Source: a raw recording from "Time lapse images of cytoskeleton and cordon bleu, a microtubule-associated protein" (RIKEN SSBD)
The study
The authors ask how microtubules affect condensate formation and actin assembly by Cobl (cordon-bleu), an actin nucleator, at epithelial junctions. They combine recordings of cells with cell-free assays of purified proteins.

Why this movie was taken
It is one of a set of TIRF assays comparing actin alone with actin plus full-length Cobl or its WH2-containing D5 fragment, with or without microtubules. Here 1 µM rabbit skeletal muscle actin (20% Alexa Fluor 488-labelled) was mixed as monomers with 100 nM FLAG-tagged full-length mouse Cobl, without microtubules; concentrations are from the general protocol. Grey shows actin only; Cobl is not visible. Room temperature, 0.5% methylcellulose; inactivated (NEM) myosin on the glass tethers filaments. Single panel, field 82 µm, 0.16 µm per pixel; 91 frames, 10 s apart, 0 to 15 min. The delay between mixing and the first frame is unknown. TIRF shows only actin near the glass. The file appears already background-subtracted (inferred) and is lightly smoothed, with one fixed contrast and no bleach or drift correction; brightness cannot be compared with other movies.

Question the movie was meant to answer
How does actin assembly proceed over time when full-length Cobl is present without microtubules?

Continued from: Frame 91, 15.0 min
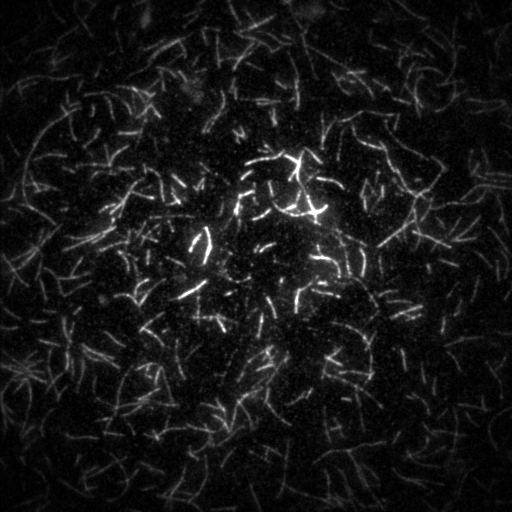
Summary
Purified actin monomers assemble in two steps, slow nucleation and faster elongation. Myosin on the glass then captures the filaments. From 0 to about 2.5 min almost no polymer was visible. Filaments then appeared, often already 1 to 2 µm long, so many probably nucleated in solution before landing. Their number surged from about 15 to 20 at 4.0 min to well over 100 by 5.8 min, mostly 2 to 4 µm long. After that, landed filaments barely lengthened, and polymer rose mainly through capture.

This rise did not stop early: total visible filament length grew by roughly a third between 10.8 and 14.0 min and levelled off only after that. Tethered filaments meanwhile swung, bent and exchanged contacts. Most apparent long lines, forks and stars came apart, so they were probably touching filaments. One line left of centre lengthened from 3 to about 6.5 µm near 9.6 min and kept that length; it may have annealed or been replaced.

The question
The movie shows the time course clearly: an apparent lag (0 to 2.5 min), a surge (4.0 to 5.8 min), then long accumulation (to about 14 min). Assembly made scattered, mobile, mostly separate filaments, with no visible branching or lasting thick bundles. Two companion actin-alone movies show first filaments at a broadly similar time. By 15 min they hold only about a half and a sixth of the visible filament length, and about 40% and 20% as many filament ends. Unbranched filaments are no longer with Cobl. More filaments rather than longer ones fits added nucleation by Cobl. Severing could also add ends: a WH2-containing fragment of human Cobl severs filaments in other work [PMC4559358]. The Cobl D5 movie ends at a similar level. The case is not closed: Cobl is unlabelled, mixing delays are unknown, there are few replicates, and capture differs between movies. Replicates with known delays, and bulk assembly measurements free of surface capture, would settle it.

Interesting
1. Landed filaments stall while others keep arriving. One rod stays near 2 µm from 3.0 to 3.7 min, when hardly any actin has polymerized, and one left of centre stays about 6 to 7 µm from 10.8 to 15.0 min, although the expected rate predicts about 6 µm more. Monomer depletion cannot explain the early stall. Many landed filaments in the actin-alone movies also hold their length, so Cobl-blocked ends are not needed. Ends pinned at the glass are likeliest; photodamage is possible. Adding fresh monomers in a second dye would show whether ends can grow.

2. Brightness may partly record time at the glass. The U's left arm loses more than half its signal between 10.8 and 13.5 min, while new arrivals are bright. Bleaching could explain this and weakens my bundle suggestions, with moderate confidence; height changes also fit. Lower light and single-filament intensity calibration would test it.

3. Filaments are more mobile with Cobl. In the actin-alone movies most hold their places and build thick, bright clusters; here they swing and swap within 10 s, as they do with D5. Cobl could weaken attachment or clustering, or the glass could simply differ. Repeating both conditions on one batch of glass would tell. The hazy patches persist from 0 to 15.0 min without becoming obvious filament sources, and are probably inert aggregates.

